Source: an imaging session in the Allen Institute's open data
# Inhibitory neurons in visual cortex hold a still image through work, rest and running

Early in its training, a mouse spent an hour in front of stripes that stood motionless for seconds at a time, and occasionally for a minute. It worked for water, then gave up and sat still, then ran. The inhibitory neurons of its primary visual cortex behaved differently in each state. During work, nearly all of them surged with its impatient licks. At rest they broke into short bursts at 4 Hz. During the run, half of them sank deeply after each change of image and then climbed until the next.

Beneath all this, the same cells kept reporting which image was on the screen. They even separated gratings of identical orientation, apparently by where the bars lay. The report was still there half a minute after the image had last changed.

## The circuit and the experiment

Cortical inhibitory neurons come in several families. Parvalbumin cells restrain the cell bodies of excitatory neurons, and somatostatin cells restrain their dendrites. VIP cells mainly inhibit other inhibitory cells, and neurogliaform cells spread slow inhibition through layer 1. Here all inhibitory types could carry the calcium indicator jGCaMP8s, so the families were recorded together and cannot be told apart.

This Allen Institute session imaged a column 400 µm wide in a four-month-old female. Eight planes, from 30 to 302 µm deep, were each sampled about 11 times a second. The account rests on 450 cells, leaving out those seen twice, lying at the edge or drifting out of focus. Activity is given as percent fluorescence above baseline (ΔF/F), and differences as percentage points. Cell counts are those that pass a statistical test corrected for the number of cells.

In this training stage, a static grating turns by 90° at unpredictable times, with no blank in between (Garrett et al., 2020, eLife). A lick within a second earns water, and an early lick postpones the change. There were 279 changes among four gratings, at 0°, 90°, 180° and 270°; 21 came with free water and are not scored. Gratings half a turn apart have the same orientation. I take them to differ in the position of their light and dark bars, although the images were not available to check.

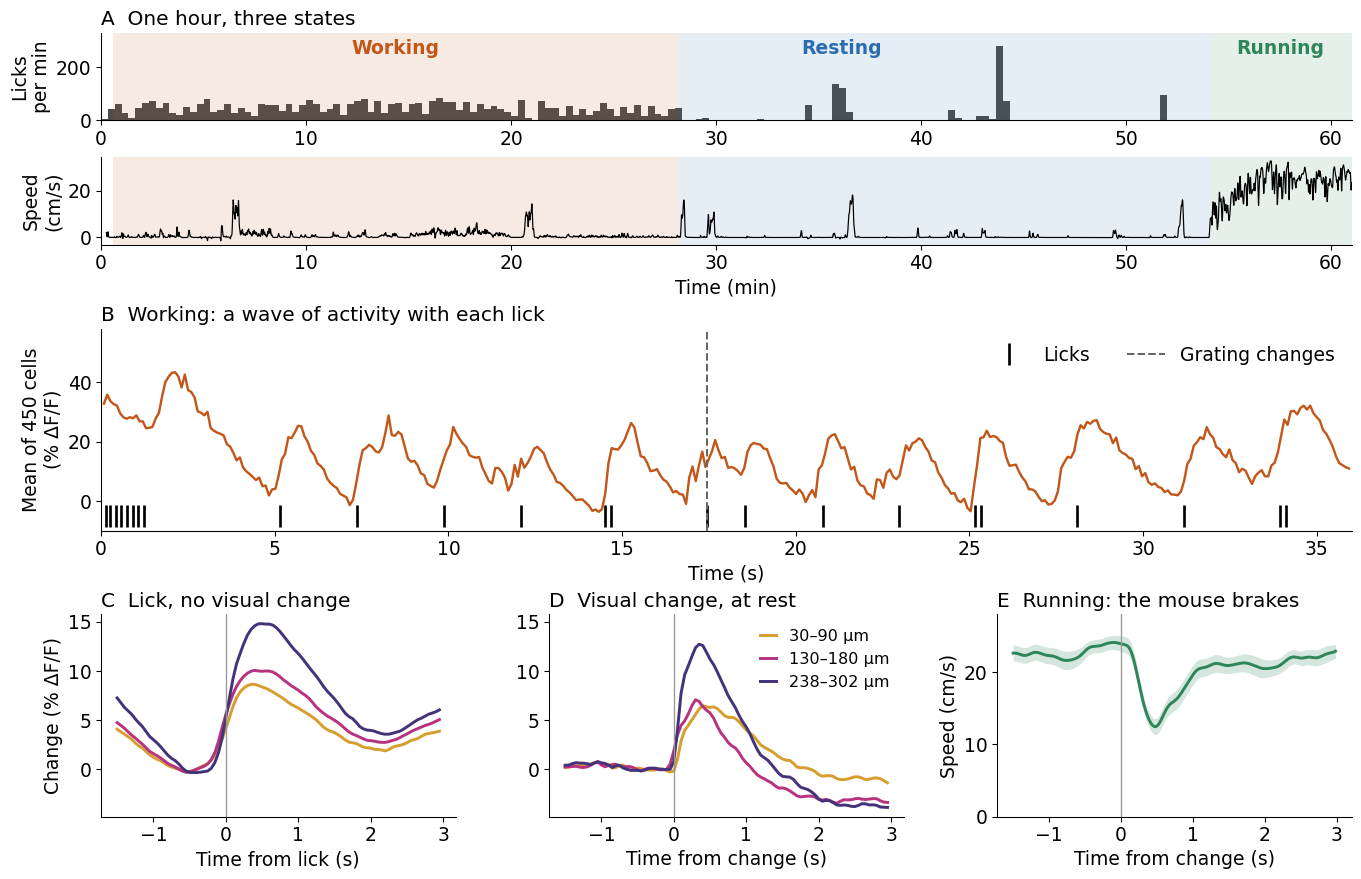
*The three states (A), an example of lick waves (B), mean responses by depth (C, D), and the mouse's reaction to a change while running (E).*

For 28 minutes the mouse worked, catching 58 of 70 changes. It also checked the spout with a lick or two about every 2.5 s, which spoiled 430 of 514 trials and produced false alarms on 7 of 9 sham changes. Yet it did see the changes: 61% drew a first lick after 0.25–0.5 s, where its checking habit predicts 11%.

It then rested for 26 minutes, apart from a few brief runs and bouts of licking, catching 7 of 148 changes. For the last seven minutes it ran and never licked, but it still braked at 35 of 40 unrewarded changes, on average from 24 to 12 cm/s within half a second. By then, at least, a missed change was usually not an unseen one.

## A lick recruits more cells than a change of image

A change of grating produced the expected brief response, beginning within about 0.1 s. In the resting mouse it excited 334 cells (74%) and suppressed 21, raising the population mean by 8 points. Below 200 µm, 86% of cells were excited, against about two thirds above. Sham changes did nothing.

In the working mouse, a checking lick with no change on the screen and no water did more. Across 418 such events, 437 cells (97%) rose and only four fell; 94% rose with licks limited to the number of resting changes. The population gained 11 points from the trough left by the previous lick, and 14 points in the deepest planes. The wave began about 0.2 s before the tongue touched the spout and peaked 0.45 s after. A successful, rewarded response produced a wave of much the same size, 12 points. In this impatient learner, inhibition in visual cortex therefore pulsed every few seconds to the animal's own rhythm.

Licks seem to have jolted the brain, briefly brightening some cells while dimming others. The wave outlasted the jolt and had one sign almost everywhere. It remained in 393 cells after full subtraction of the glow from the surrounding mesh of axons and dendrites, the neuropil. It was also 9 points in the quarter of licks with the least wheel movement.

The signal is probably not about the tongue. Small movements on the wheel without licking raised the population by roughly 10 points and tended to recruit the same cells. Reward and punishment are known to activate VIP cells across the cortex (Szadai et al., 2022, eLife), but this wave needed no reward and reached far more cells than one family could supply. My guess is a brief burst of arousal or motor-related input, spread through the local network.

## Selectivity for a motionless grating does not fade

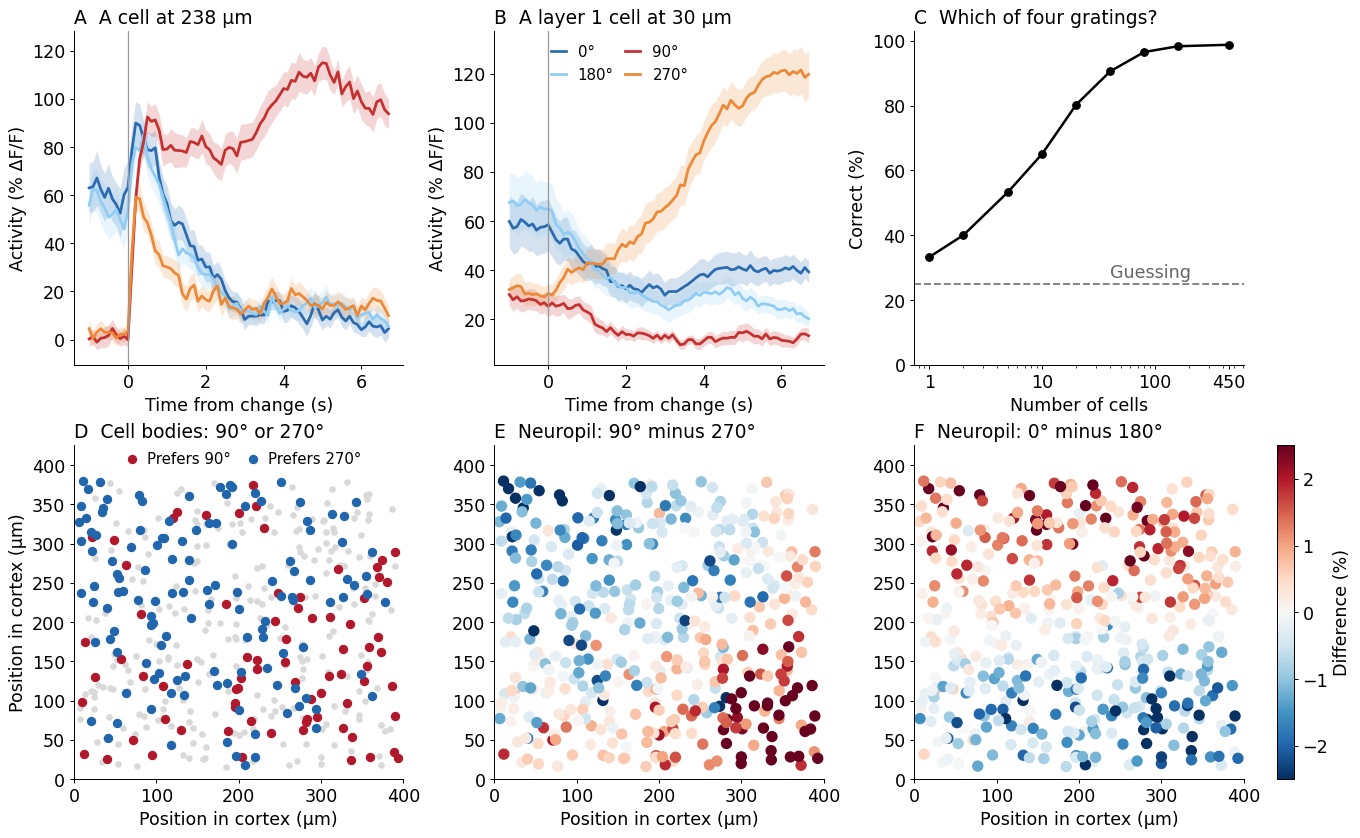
*Two of the most selective cells at rest (A, B), readout of the grating (C), and preferences across the cortical surface with all depths overlaid (D–F). Activity before time zero reflects the previous grating.*

Once the brief response had passed, the cells settled into a pattern specific to the new image. Between 3 and 6.5 s after a change, on 120 resting trials with the wheel still, 350 cells (78%) distinguished among the four gratings. With the trial labels shifted in time, typically none did. Selective cells were common at every depth, from 64% in the top two planes to 86% in the bottom three.

Orientation explained only part of this. Of the 263 cells that separated the two orientations, 250 preferred the 90°/270° pair. At rest that pair held the population at 21% ΔF/F, against 12% for the other. More surprisingly, 260 cells (58%) separated two gratings of the same orientation. In all, 205 told 90° from 270° and 128 told 0° from 180°, with preferences running both ways. The deep cell in panel A stays near 100% ΔF/F for one grating and near 15% for its twin.

These differences grew with time. Among cells that separated 90° from 270°, the gap on held-out trials was 9 points at one second and 27 points at five. Part of that growth is calcium accumulating. Spiking inferred from the same traces shows a selective burst at onset, a lull near one second, and a return to full strength by three to four seconds. Some cells, like the layer 1 cell in panel B, skipped the burst and simply climbed for six seconds.

Few cells were needed to read the image. From one second of activity, five seconds after the change, 20 random cells identified the grating on 80% of held-out trials. Forty cells reached 91% and the whole population 99%. Guessing gives 25%, or 50% if the alternation of orientations is known. When the working mouse's licks kept one grating on screen for more than half a minute, the population still identified it in 17 of 18 cases.

Parvalbumin cells are known to be broadly tuned, though neighbours differ in ways that match their excitatory partners (Znamenskiy et al., 2024, Neuron). Broad tuning for orientation need not erase position. An inhibitory cell that pools inputs from one small patch of the visual field should still care whether a light bar, a dark bar or an edge falls there. Small eye movements may keep that input fresh, but gaze was not available here.

## Preferences form a gradient across the cortex

The cortex maps visual space, so if bar position is what matters, preferences should shift across its surface. They partly did. Toward one corner of the field, 16% of the cells that separated 90° from 270° preferred 90°. Toward the opposite corner, about 275 µm away, 65% did. The gradient ran the same way in all seven planes from 90 to 302 µm, though weakly in some, and was unclear among layer 1 cells.

The neuropil, which averages over many cells, showed it more cleanly. Preference correlated with position at 0.72 in the neuropil and 0.31 in cell bodies. The cell-body gradient survived full neuropil subtraction (0.28), so it was not borrowed light. The 0°/180° pair made its own gradient of similar strength.

The likely reading is that a stationary pattern lays a stationary pattern of inhibition over the cortex, around which individual cells scatter widely. One result fits less well. The two gradients lay about 35° apart, whereas perpendicular bars on an undistorted map should give perpendicular gradients. The field may be too small to show the bands' true direction, and visual space was not mapped independently.

## Preferences outlast the changes of state, but running reshapes some

Between the two halves of the rest period, the cells' preferences correlated at 0.87 for orientation, 0.88 for 90° against 270°, and 0.64 for 0° against 180°. Of the cells with a 90°/270° preference at rest, 87% leaned the same way during work, and 87% during the run. A readout trained only at rest identified 97% of gratings during work and 86% during the run, once each state's mean activity was removed.

All six errors during the run confused 0° with 180°. Preferences within that pair were reliable during the run itself (0.82), but matched the resting ones poorly (0.38). Orientation preferences matched little better (0.45), while those for 90° against 270° held (0.76). The 0°/180° neuropil gradient also gave way to a band across the middle of the field, while the 90°/270° gradient stayed put. A sideways shift of gaze during running could do this, if the 0° bars are vertical as convention suggests. It would move vertical bars across the retina and leave horizontal ones in place. That is a guess, and running may also have changed the cells' tuning.

## At rest the network rings at 4 Hz

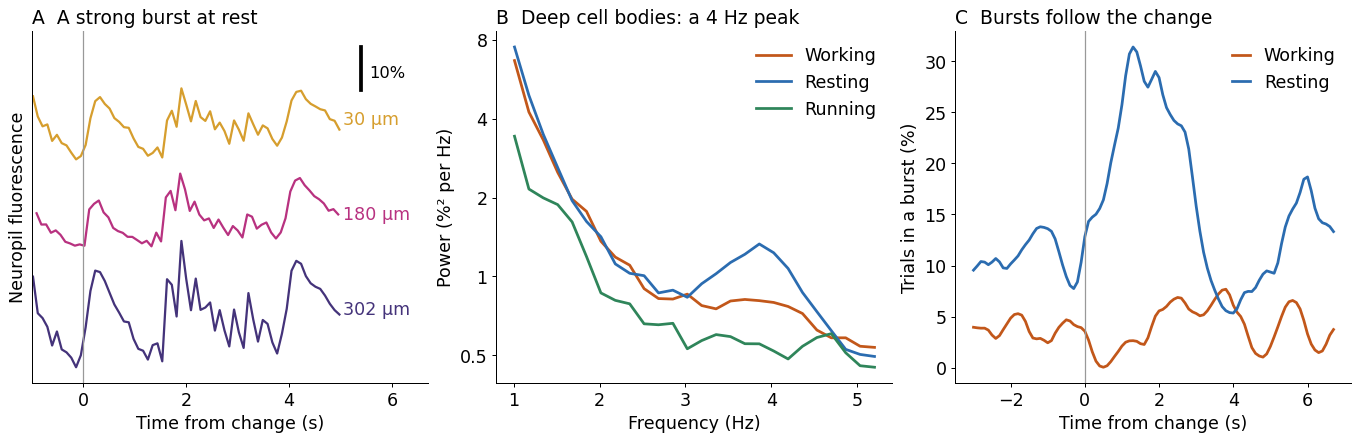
*One of the strongest bursts, seen in the neuropil at three depths (A), the rhythm in cell bodies below 200 µm (B), and the timing of bursts (C).*

When the mouse stopped working, a rhythm near 3.9 Hz became prominent. It came in bursts of about a second, nearly synchronous from layer 1 to the deepest plane. Bursts filled 13% of still time during rest and 5% of still time during work. None occurred while the resting mouse moved, and the 4 Hz peak vanished during the long run.

A change of image tended to set the rhythm off after a delay. Bursts occupied 27% of the time from one to three seconds after a resting change, against 12% beforehand. Mean activity was lower during bursts than outside them, 15% against 18% ΔF/F, so the cells were more synchronized without being more active.

The planes were scanned at staggered times, and their phase offsets match a true 4 Hz signal rather than a faster heartbeat caught at the wrong rate. Tissue movement should brighten some cells as it dims others. Yet even with the neuropil fully subtracted, 248 cells followed the rhythm in phase and only ten opposed it. Deep cells took part most often, 68% against just under half of the rest.

This is probably the 3–6 Hz rhythm recorded electrically in the visual cortex of immobile mice, which is strongest in layer 4 and may be a counterpart of primate alpha (Senzai et al., 2019, Neuron). A loop between thalamus and cortex is a plausible source. In this mouse, the same visual event was followed by ringing mainly when the animal had stopped acting on it.

## Fluctuations at rest predict which cells stay active in a long run

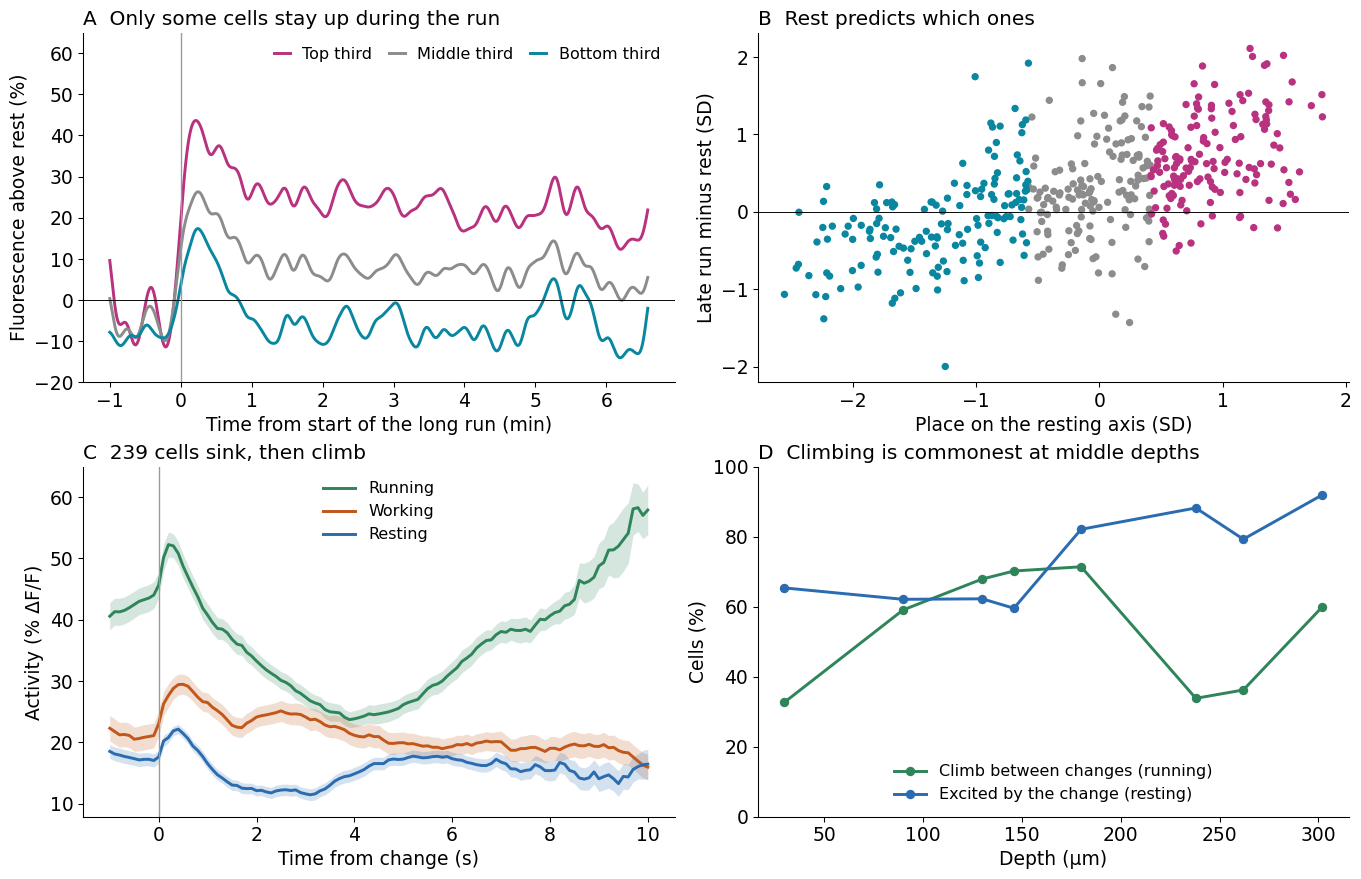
*Cells divided by their fluctuations at rest differ throughout the run (A, B). Many also follow a slow cycle between changes (C, D). Shading shows standard errors.*

With stimulus responses set aside, pairs of cells correlated at 0.28 during work and 0.26 at rest (0.19 with the wheel still), but only about 0.1 during the run. At rest, cells more than 300 µm apart were as correlated as close neighbours. One common fluctuation, with the same sign in 98% of cells, carried about 30% of the variance. Such sharing makes behaviour easy to detect but limits the gain from pooling. Five cells told a lick from a pause 79% of the time, and all 450 reached only 87%.

A second pattern, carrying 11% of the resting variance, was a seesaw: some cells rose as others fell. Cells lay along a continuum between its ends, without forming separate clusters. Their order on this resting axis was almost identical during work (correlation 0.95).

The axis foretold what a long run would do. Six earlier runs, each under half a minute, excited the population broadly: 312 cells rose in all six and three fell in all six. That agrees with reports that running activates all the main inhibitory families during visual stimulation (Pakan et al., 2016, eLife). The long run began the same way, with the median cell 25% brighter than at rest. Most of that gain disappeared within a minute. Over the last four minutes the median cell was only 7% brighter, although speed had risen from 11 to 25 cm/s.

By then the top third of the resting axis remained 21% above rest, while the bottom third sat 5% below. Place on the axis predicted the late response with a correlation of 0.60, and did so in every plane except layer 1. The gap between the two ends, about 27 points, was already open in the first half minute, and both then sank by a similar amount. Bleaching or changing blood volume could contribute to that shared decline, but would hardly sort neighbouring cells by their earlier fluctuations.

Cells at the bottom of the axis were also more tightly locked to the 4 Hz rhythm. Bugeon et al. (2022, Nature) found a similar continuum among molecularly identified inhibitory cells. It ran from types active in oscillatory rest to types active in arousal, and went with differences in acetylcholine receptors. The axis here may be the same one. In this run, a passing lift of nearly all cells was laid over a lasting difference between them.

## During the run, half the cells climb between changes

Running also brought out a slow cycle. After each change and its brief response, many cells sank to a minimum at about four seconds. They then climbed until the next change, usually 7–12 s after the last. The climb appeared in 239 cells (53%) and averaged 17 points, while 42 cells declined. Cells chosen on half the intervals climbed on the other half too, in 40 of 44 intervals overall.

A smaller, quicker version was present at rest. About 60% of all cells dipped at two to three seconds and recovered by five, and the running climbers regained about 6 points. Only 27 cells kept climbing beyond four seconds at rest, and eight during work, when most changes brought water and licking.

Running climbers made up 70% of cells at 130–180 µm and 60% in the deepest plane, but only about a third in layer 1 and at 238–262 µm. Speed did not drive the climb. It was as large when the mouse barely braked, and speed differed by only 0.1 cm/s between its start and end. Time since the change predicted at least a third of the variance in these cells' mean activity, and speed almost none.

In well-trained mice, VIP cells are suppressed by familiar images and ramp up between them (Garrett et al., 2020). The climb here could be a slower relative, and VIP cells could be among the climbers. It is tempting to call it expectation, but it was not seen when the mouse was working for water and was largest when it ignored the spout. Huang et al. (2026, Science Advances) argue that such ramps reflect relaxation from the previous stimulus. My guess is similar: each new image suppresses these cells for several seconds, and the steady drive of running gives them further to fall and recover.

## What one hour cannot settle

The three states came once each, in one mouse, so state is entangled with time, thirst and the pace of the changes. No pupil or eye measurements were available, and no cell's family is known. The well-supported result is that inhibitory cells here carried two things at once: a broad signal that changed character with behaviour, and a cell-by-cell description of the image that largely survived those changes.

